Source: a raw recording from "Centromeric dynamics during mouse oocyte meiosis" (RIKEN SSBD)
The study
Confocal time-lapses of mouse oocytes in meiosis, on SUMO, PIAS ligases, Sgo2 and PP2A at centromeres, and on centromeric cohesion.

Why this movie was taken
It is one of several recordings of oocytes expressing dominant-negative PIAS tethered to kinetochores, through a Rec8 fragment that by its name is either cleavable or non-cleavable (nc). This oocyte expresses the non-cleavable form, mNeonGreen-PIAS(dn)-Rec8f(nc)-CENP-C; "mut" in the file name presumably means this. Left: fluorescence, a maximum projection of 10 planes 2.6 µm apart; green is mNeonGreen on the fusion, magenta is H2B-mCherry (chromosomes). Right: transmitted light, middle plane only. Field 30 µm, 0.119 µm per pixel. 161 frames about 5.86 min apart, 0 to 937.1 min; the stage at the first frame is not recorded. Limits: depth is lost in the projection, so the two panels need not show the same plane; jumps of the whole field are probably the microscope re-centring on the chromosomes; 9 frames are missing and black; bleaching is uncorrected; images are smoothed, gamma 0.8, with fixed contrast per channel, so weak green may be mostly background.
Question the movie was meant to answer (inferred from the record): where is the tethered fusion over time, and how do the chromosomes behave during meiosis when it is present?

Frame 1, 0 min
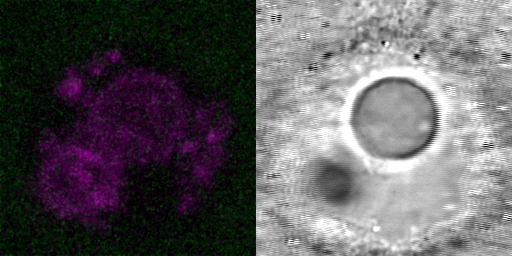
This mouse oocyte is still in prophase I arrest: its nucleus, the germinal vesicle, is intact. In transmitted light, smooth nucleoplasm about 20 µm across excludes the granular cytoplasm and holds a compact nucleolus about 10 µm wide; the smaller, blurred dark body is probably a second nucleolus out of focus. H2B-mCherry shows decondensed chromatin, spread in a faint veil with denser clumps, some probably heterochromatin beside the nucleoli. No separate bivalents have formed.

In normal meiosis, the nuclear envelope breaks down, chromosomes condense, and a spindle aligns bivalents held together by Rec8 cohesin. At anaphase I, separase cleaves arm Rec8, while Sgo2 and PP2A protect centromeric Rec8, so sister chromatids stay paired until meiosis II.

PIAS ligases promote SUMO attachment. Here CENP-C should carry dominant-negative PIAS to kinetochores and interfere with SUMOylation there. The non-cleavable Rec8 linker should resist separase, keeping the inhibitor in place beyond anaphase I; a cleavable linker would presumably release it. The test is whether chromosomes still align, segregate and keep sisters together.

The mNeonGreen fusion shows no centromeric foci above background. It may not yet have accumulated, or may be too dim to detect while centromeres lie within dispersed chromatin.

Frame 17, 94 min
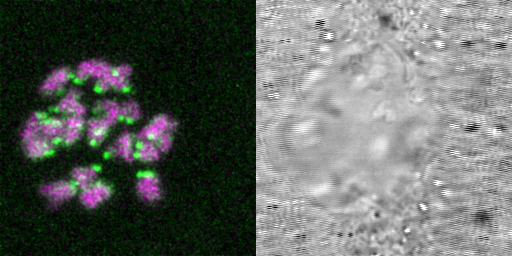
The oocyte has left prophase arrest. Its nucleus was still intact at 47 min, with H2B-mCherry chromatin ringing the large nucleolus. By 53 min the smooth nuclear outline and both large nucleoli were gone, so germinal vesicle breakdown took about one frame interval, roughly 6 min. A sphere about 3 µm wide, probably a nucleolar remnant, lingers to about 70 min, and a thin, folded border, probably collapsed envelope, still surrounds the clear zone from 70 min on. Cdk1-cyclin B, the usual driver, probably disassembled the lamina and nucleoli while condensin compacted the chromatin. H2B now marks thick, separate chromosome bodies, some overlapping in projection.

The fusion now sits in discrete foci, first clear at 59 min, within about 12 min of breakdown, and brighter by 94 min, mostly at chromosome edges and ends, as expected for telocentric mouse kinetochores. CENP-C targeting therefore works. Ongoing translation, access after breakdown or centromere compaction could each explain the late appearance.

Many foci face the middle of the chromosome group, as in the isolated chromosome with its signal at the inner end. Microtubules gathering there may be engaging kinetochores, but the spindle is unlabelled. Nothing has aligned yet, which fits early prometaphase I.

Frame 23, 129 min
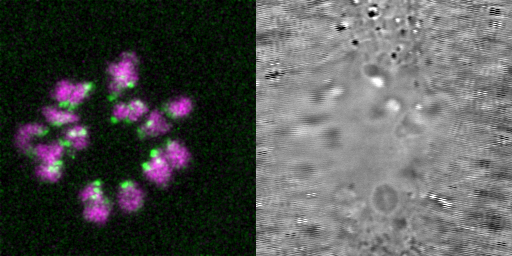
The bivalents have moved out of the middle of the former nuclear region and arranged themselves in a ring. A central gap opens mainly between 105 and 117 min, and by 129 min about 7 µm is free of H2B-mCherry. Because the projection combines many depths, an empty centre suggests a belt seen nearly end-on rather than a closed shell. In normal mouse oocytes, microtubules form a ball and chromosomes move along its surface to the rim of the future equator, making a prometaphase belt before they are stretched between the poles [PMC12457643]; something similar is probably happening here, though microtubules are unlabelled.

Many fusion foci lie on the inner side of the bivalents, with arms pointing outward, consistent with kinetochores contacting a central array. Bivalents also look rounder and better separated, partly from condensation and partly from less overlap. The folded envelope remnant still borders the clear zone at 117 min and is no longer distinct by 129 min. So the tethered inhibitor has not prevented this early congression.

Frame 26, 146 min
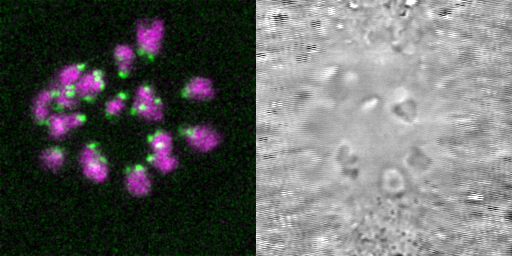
The bivalents are still in prometaphase I, and the ring has loosened rather than tightening into a plate. Neighbours move independently: the overlapping pair on one side of the gap separates by 141 min, one bivalent shifting outward, while two at another edge also become distinct. The gap persists but is less regular, so a simple belt seen end-on fits less well; a tilted or incomplete belt, or chromosomes scattered over a microtubule ball, are alternatives.

Kinetochores carrying the fusion still mostly face inward, often with several foci along the same inner side of one bivalent. This suggests lateral contacts, or homologs both facing the central array, rather than stable biorientation. One small bivalent near the gap has foci at opposite ends, so it may be turning toward biorientation, but projection makes this uncertain. In normal mouse oocytes, biorientation takes hours of attachment and correction, so its absence now is not evidence of a PIAS(dn) defect.

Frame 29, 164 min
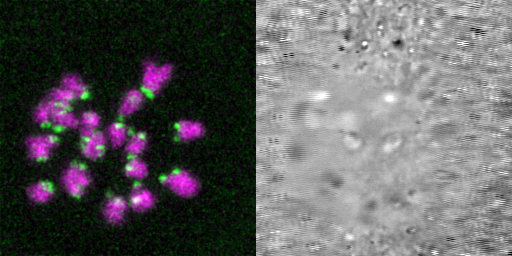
The bivalents are still in prometaphase I, and several now lie in what was the central clear zone, so the ring has broken up without forming a plate. The group shifts as a whole, but its members also change places relative to each other. This favours chromosomes spread over a microtubule ball, or a tilting belt, over a stable belt seen end-on; movement in depth could add to the effect.

Attachment looks uneven. The outlying bivalents keep paired fusion foci at their inner ends, arms trailing outward, as if both homologs' kinetochores face the same central array. The small bivalent holds foci at opposite ends through 158 min while its axis turns, strengthening the case for tension across it, but it cannot be followed confidently by 164 min. A larger one near the lower edge also shows foci at both ends, though overlap may explain this.

The fusion stays at kinetochores with no clear loss. Such remodelling is normal for this stage, so no PIAS(dn) defect is evident.

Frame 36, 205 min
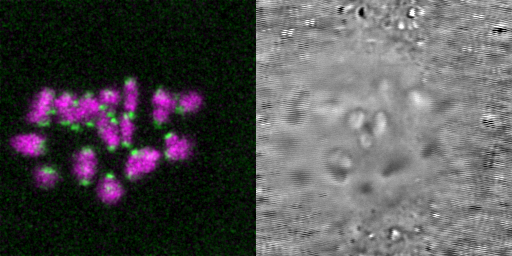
The oocyte is still in prometaphase I, but the bivalents are starting to share an axis, probably because the microtubule ball is becoming a bipolar spindle. The group flattens steadily after 176 min, from about 21 to 15 µm along that axis, while staying about 21–23 µm across, and many bivalents gather into a crooked band.

More bivalents now carry fusion foci at opposite ends. Two slim ones, lined up end to end from 193 min, are drawn out to about 4 µm along the shared axis, as expected if homologous kinetochores are pulled apart while arm cohesion holds. Rotation in projection could add to this. The larger bivalent suspected at 164 min apparently keeps foci at both ends, so overlap alone is a less likely explanation.

Others, on the far side of the gap and at the edges, still show foci mainly on their inner side, so biorientation is partial. Kinetochores carrying PIAS(dn) therefore seem able to attach and bear tension, about 2.6 h after breakdown. That timing is unremarkable: other work places the start of spindle elongation in control mouse oocytes about 2 h after breakdown [PMC12457643].

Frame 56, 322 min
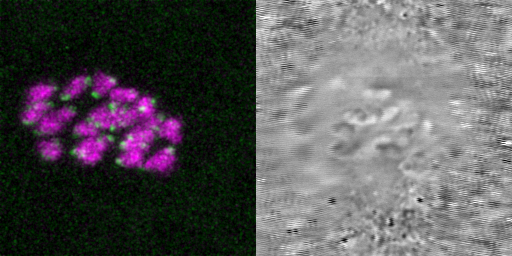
The bivalents are still in prometaphase I, but most now share an orientation, which points to a bipolar spindle in place of the microtubule ball. Slim bivalents with PIAS(dn) foci at both ends, some about 5 µm long at 246 min, lie nearly parallel by 281 min. Their common axis turns gradually by more than half a right angle between 205 and 322 min, probably because the whole spindle rotates.

Alignment lags behind orientation. The crooked band at 205 min did not mature into a plate: the bivalents spread again, with outliers until 305 min, then draw into a compact group of about 19 by 12 µm by 322 min, still several bivalents deep along the axis. They may be oscillating, or a tilted plate may look broad in projection. About 4.5 h after breakdown, this is not clearly abnormal.

No bivalent visibly separates, so arm cohesion appears intact. The fusion remains at kinetochores, but its foci have faded steadily, to a bit over half their brightness at 94 min. An oocyte carrying the cleavable form fades in the same way, so bleaching or ordinary turnover is more likely than an effect of this linker.

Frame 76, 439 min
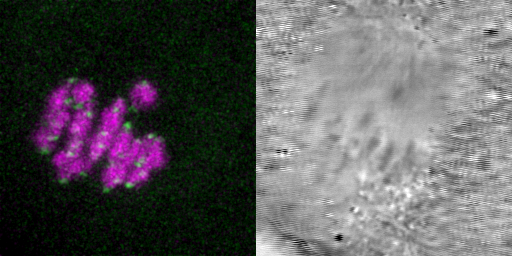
The bivalents have now drawn into a metaphase I-like band, as the bipolar spindle pulls homologous kinetochores toward opposite poles. The group is still scattered at 340 min, merges by 363 min and is most compact at 422 min, about 16 µm across and 8 µm deep, with PIAS(dn) foci along both faces. Kinetochores carrying the fusion can therefore support near-complete congression, about 6 h after breakdown.

By 439 min the bivalents are more stretched: one slim one is about 7 µm long, and longer rods may be two end to end. This could be high tension, a change in tilt, or the first hint of anaphase I, but no clean gap separates homologs. One rounded chromosome now lies off the band on the poleward side, perhaps a bivalent that lost alignment or was hidden in projection.

What looks like the oocyte's edge enters the field at 439 min, roughly in line with the chromosome axis, so the spindle is probably migrating toward the cortex.

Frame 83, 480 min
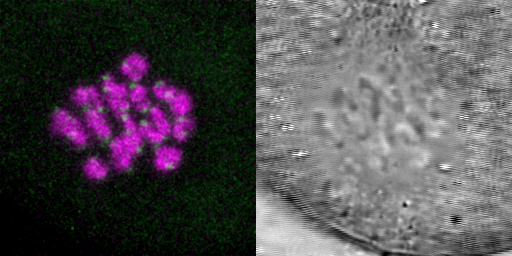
The oocyte is still in metaphase I or late prometaphase I, and its spindle is probably rocking rather than disassembling. Between 439 and 457 min the band opens into a roughly round array about 17 µm across, with many bivalents foreshortened. In transmitted light, many of them lie together in the mid-plane across the clear spindle zone, as expected for a plate turned face-on. By 474 min the array is broad and shallow again, with parallel bivalents, then opens partly by 480 min. Wholesale loss and recovery of alignment is less likely.

Alignment is nevertheless incomplete: rounded chromosomes lie on both poleward sides at 474 and 480 min, so the compact band at 422 min may have hidden some misalignment.

At most about 20 bodies are distinguishable and no two sets move apart, so the stretching at 439 min was not the onset of anaphase I. PIAS(dn) foci persist but look weaker, perhaps from bleaching or depth. The chromosomes stay about 6–7 µm from the oocyte edge, showing no clear further migration.

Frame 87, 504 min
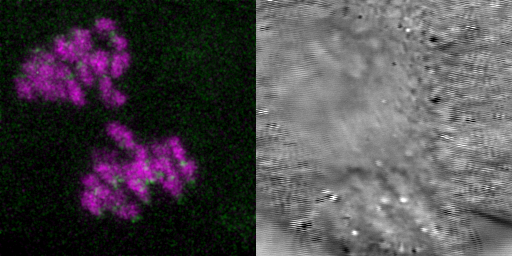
The oocyte has entered anaphase I, with two chromosome sets about 15 µm apart at 504 min where there was a single mass at 498 min. The off-plate chromosomes had merged with the main mass by 492–498 min, so late congression, or a change of tilt, preceded separation. APC/C and separase were then probably activated, cleaving arm Rec8 and releasing homologs to opposite poles about 7.5 h after breakdown, not unusually late. The non-cleavable Rec8 piece belongs to the tethered fusion, so it need not lock chromosomes together.

One chromosome trails from each set toward the other, about 2 µm apart, probably late-separating homologs; no continuous bridge is visible.

PIAS(dn) foci are at their dimmest so far at 498–504 min, though still visible in both sets. They sit along the edges of the chromosome mass just before separation, as expected for kinetochores pulled poleward. Foci at this moment do not by themselves show that the linker resists separase: an oocyte with the cleavable form also keeps visible foci just after its homologs separate. Sister cohesion cannot be judged in these overlapping masses. The cortex beside one set now appears to bulge, possibly beginning polar body extrusion.

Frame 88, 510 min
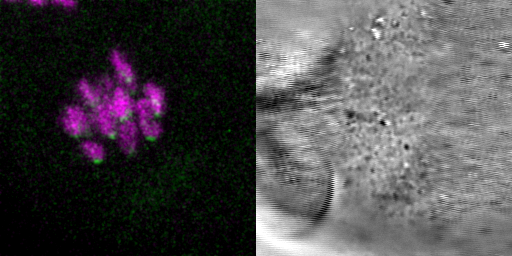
The two homolog sets are still moving apart in anaphase I, and the clear gap between them widens from about 2 to about 7 µm. One set now lies mostly outside the field. In the remaining set, which was the one nearer the cortex at 504 min, at least nine chromosomes can be resolved, several with PIAS(dn) at their poleward end and arms trailing toward the midzone, as expected when kinetochores lead. The trailing chromosome also carries its focus at the end facing its own set, so it is probably following late; no bridge is visible.

Several chromosomes show one compact focus each, and no obvious single chromatids are loose. This suggests that sister kinetochores are moving together with centromeric cohesion intact, although overlap prevents a full count. The fusion is still at kinetochores a few minutes after separase presumably acted, but cleavage of the linker is not reported by anything in this movie.

A dark indentation now reaches in from one side near the gap in transmitted light, possibly the cytokinetic furrow. The rounded body nearby contains no visible chromosomes, so it may be a bleb rather than the polar body.

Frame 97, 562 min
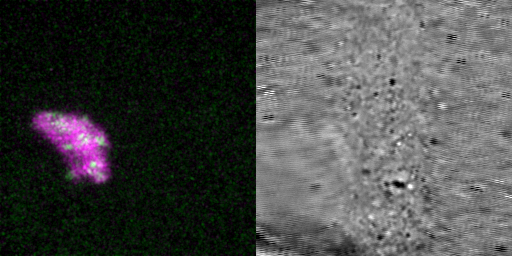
The oocyte has probably moved from anaphase I into telophase I, or the brief transition toward meiosis II: the visible homolog set has collapsed into one compact mass. At 515 min, the trailing chromosome is back beside its set and individual chromosomes are still distinct. By 539 min most have merged into a body about 8–9 µm across, which becomes a curved band about 11 by 5–6 µm by 551–562 min. H2B-mCherry stays dense, with no visible decondensation, as is normal between the mouse divisions. Falling Cdk1 activity and spindle shortening probably drive the clustering.

The fusion signal brightens again as the set collapses: its foci roughly double between 510 and 556 min, and a fainter signal spreads over the whole chromatin. Crowding explains part of this, but total H2B barely changes while total fusion signal over the chromosomes about doubles, so more fusion is probably binding. An oocyte with the cleavable form shows the same telophase rise, so neither the rise nor the persistence is evidence of a separase-resistant linker. Foci lie largely along the convex, probably poleward face at 545–551 min. Sister cohesion is hidden by the crowding.

The second set stays out of view. The same set can probably be followed throughout; granular cytoplasm fills the rest of the field, and by 556–562 min a curved cell edge lies beyond the set's concave side, perhaps the forming polar body. The followed set is therefore probably the oocyte's own, although it was the one nearer the cortex at 504 min.

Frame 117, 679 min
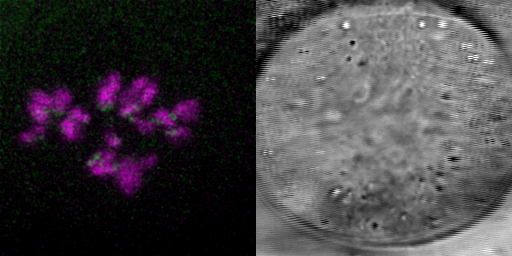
The oocyte has completed meiosis I, and two cells can now be told apart. The followed homolog set, probably the oocyte's own, loosened from 568 min into a band about 20 µm long by 597 min, with individual chromosomes and paired arms visible again at 603 min, as expected when a meiosis II spindle begins to form. It lies in granular cytoplasm, just outside the curved border of a second cell. By 633 min it is a cluster about 8–9 µm across, partly cut off by the field edge, and after about 650 min it leaves view.

The second cell, seen with a complete-looking border by 650 min, holds the other set and is probably the first polar body. At about 30 µm across it is far too small to be the oocyte; sibling oocytes in this dataset, with either linker, also show wide, flattened polar bodies.

The polar body chromosomes stay condensed but spread over roughly 20 µm without aligning by 679 min, so this scatter says nothing about the oocyte's own metaphase II. Many are V-shaped or paired, some with dim PIAS(dn) foci near the junction, as expected for sisters joined at centromeres after losing arm cohesion. The smaller bodies could be single chromatids or dyads seen end-on. The bright telophase fusion signal was brief: foci had fallen to about a third of it by 603 min and stay dim.

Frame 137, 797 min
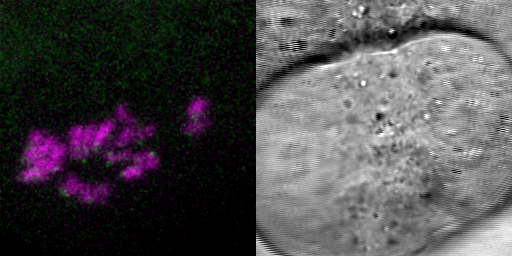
The chromosomes in this probable polar body remain condensed but fail to form a plate, while the cell itself begins to deform. Between 697 and 756 min, many arms point outward and dim PIAS(dn) foci line the edge of a clear center about 4 µm wide. Kinetochores are probably gathered around a shared microtubule array, perhaps a disorganized or monopolar spindle, although microtubules are unlabelled. The fusion therefore persists about 5 h after anaphase I onset, with only weak foci by 797 min.

From 738 min, a two-part body is left apart from the others, its gap widening to about 3.5 µm, while chromosomes at the opposite end merge into a compact mass. A shallow notch and a granular band develop between two unequal cell lobes, with the isolated body in the smaller lobe. This may be fragmentation or an attempted division; mouse first polar bodies often degenerate. No two sister sets move apart, so this is not a normal anaphase. The oocyte's own chromosomes remain out of view.

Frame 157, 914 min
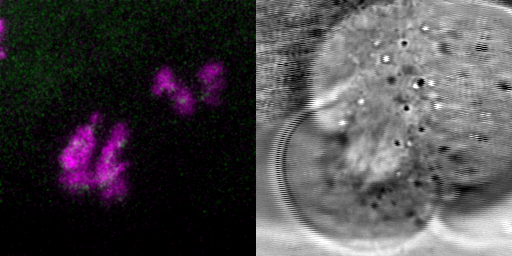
The probable polar body is constricting and blebbing at once, while its chromosomes become unequally distributed. Between 814 and 873 min, notches deepen on opposite sides to leave a neck about 19 µm wide, then change little by 914 min. One notch is partly made by a bleb: from 838 min the surface lifts beside it, by 849 min a clear, granule-free bulge about 10 µm wide protrudes, and granules fill it by about 884 min. Such bulging is expected when pressure pushes membrane off a weakened cortex, so the constriction could be an abortive furrow, contraction during fragmentation, or both; actin and myosin are not labelled. No complete boundary separates the lobes. The lobe holding the isolated body now looks at least as large as the other, helped by the bleb.

The ring breaks up as the cell constricts. A few chromosomes join the isolated body's side, while the rest collect beside the constriction into two parallel bands about 4 µm apart. The bands form where a dense mass and its neighbours already lay apart at 808 min, and their spacing does not grow after they become distinct at about 843 min, so two crowded clusters fit better than sisters separating in an anaphase II-like step. Only weak PIAS(dn) foci remain, too faint to judge sister cohesion.

At 896–914 min another H2B-positive set enters outside this cell, over cytoplasm with more diffuse fusion signal, probably the oocyte's own chromosomes.

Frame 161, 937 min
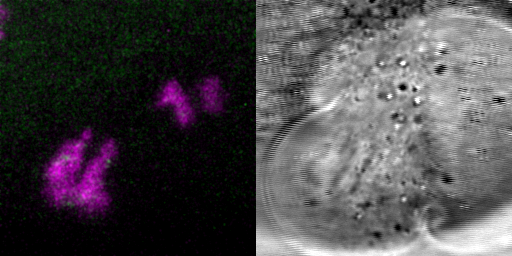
The probable polar body has stalled partway through constricting. Its two chromosome bands stay about 3.5–4 µm apart and joined at one end, as expected for two crowded clusters rather than separating sisters. The neck persists without a clear further narrowing, and no boundary closes across it. The minority group nevertheless drifts about 2 µm farther from the bands, perhaps as the cell changes shape rather than by spindle pulling.

Chromatin stays dense, with no sign of nuclear reformation. A few PIAS(dn) foci remain, including one recurring between the left band and the small body at its tip and another on the right band's outer edge. The fusion thus still marks some kinetochores about 7 h after anaphase I onset. This cannot be credited to the non-cleavable linker, because a probable polar body in an oocyte with the cleavable form also keeps foci for hours.

Overall, this oocyte congressed and separated homologs with the tethered inhibitor present. Its own chromosomes were followed only into the start of meiosis II, so effects on sister cohesion remain unresolved. Polar body disorder may simply reflect degeneration, since sibling polar bodies with either linker also scatter their chromosomes.

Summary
The oocyte leaves prophase arrest when its nuclear envelope breaks down between 47 and 53 min, and its chromatin condenses into bivalents. CENP-C targeting places PIAS(dn) at their kinetochores. Bivalents form a ring by 129 min, kinetochores mostly inward, as expected around a microtubule array. From 176 min they begin to share an axis, and many show foci at opposite ends, consistent with homologs pulled toward opposite poles while arm cohesion holds. They form a metaphase I-like band by 422 min, though several lie off it at 480 min. Homolog sets separate between 498 and 504 min, about 7.5 h after breakdown, presumably after separase cleaves arm Rec8, with kinetochores leading. One set, probably the oocyte's own, compacts by 562 min, loosens into distinct chromosomes by 603 min, clusters again by 633 min and leaves view by about 660 min. From 627 min the view mainly follows a small cell, probably the first polar body. Its chromosomes stay condensed, never form a stable plate, and are split unequally as the cell constricts and blebs from 814 min, then stalls. Microtubules, separase and SUMO are all inferred.

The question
This movie answers it partly. The fusion shows no foci at 0 min, appears at kinetochores by 59 min, and marks them through prometaphase and metaphase I, fading about threefold between 94 and 498 min. Its signal on chromosomes then about doubles in telophase (510–556 min), falls by 603 min, and a few foci persist at 937 min. An oocyte with the cleavable form fades and rebrightens in the same way, and a probable polar body in another keeps foci for hours, so persistence does not show that this linker resists separase. Chromosomes carrying the fusion orient, congress and separate in anaphase I (504–510 min), with some trailing but no visible bridge. Sister cohesion and meiosis II are unresolved, because the oocyte's own chromosomes were crowded and then out of view. With single sibling oocytes compared and no untethered control, no effect can be assigned to PIAS(dn).

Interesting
1. Off-plate chromosomes at 474–480 min precede anaphase by under 30 min, and one chromosome trails from each set. Other work finds that a single bivalent can keep the checkpoint active in mouse oocytes [PMC3220673], yet rare misaligned bivalents do not stop meiosis I [PMC3898714]. The checkpoint may have tolerated incomplete alignment, or PIAS(dn) may slow error correction. Confidence is low to moderate, because tilt can mimic misalignment. Track kinetochores in 3D with Mad2 and a spindle marker, against a tether lacking PIAS.

2. The fusion rebrightens on telophase chromatin (510–556 min) while total H2B stays level, so more of it probably binds as homologs cluster. This could reflect falling Cdk1 activity, new translation or less depth. Confidence is high in the rise, which recurs with the cleavable form, and low in its cause. Image an untethered CENP-C fusion and photobleach foci before and after anaphase.

3. The probable polar body constricts and blebs around unequally divided chromosomes (814–937 min). This could be abortive cytokinesis or degeneration. Confidence in the shape change is high, but in its cause low, and scattered polar body chromosomes occur with either linker. Image microtubules, myosin II and a death marker, and compare uninjected oocytes.

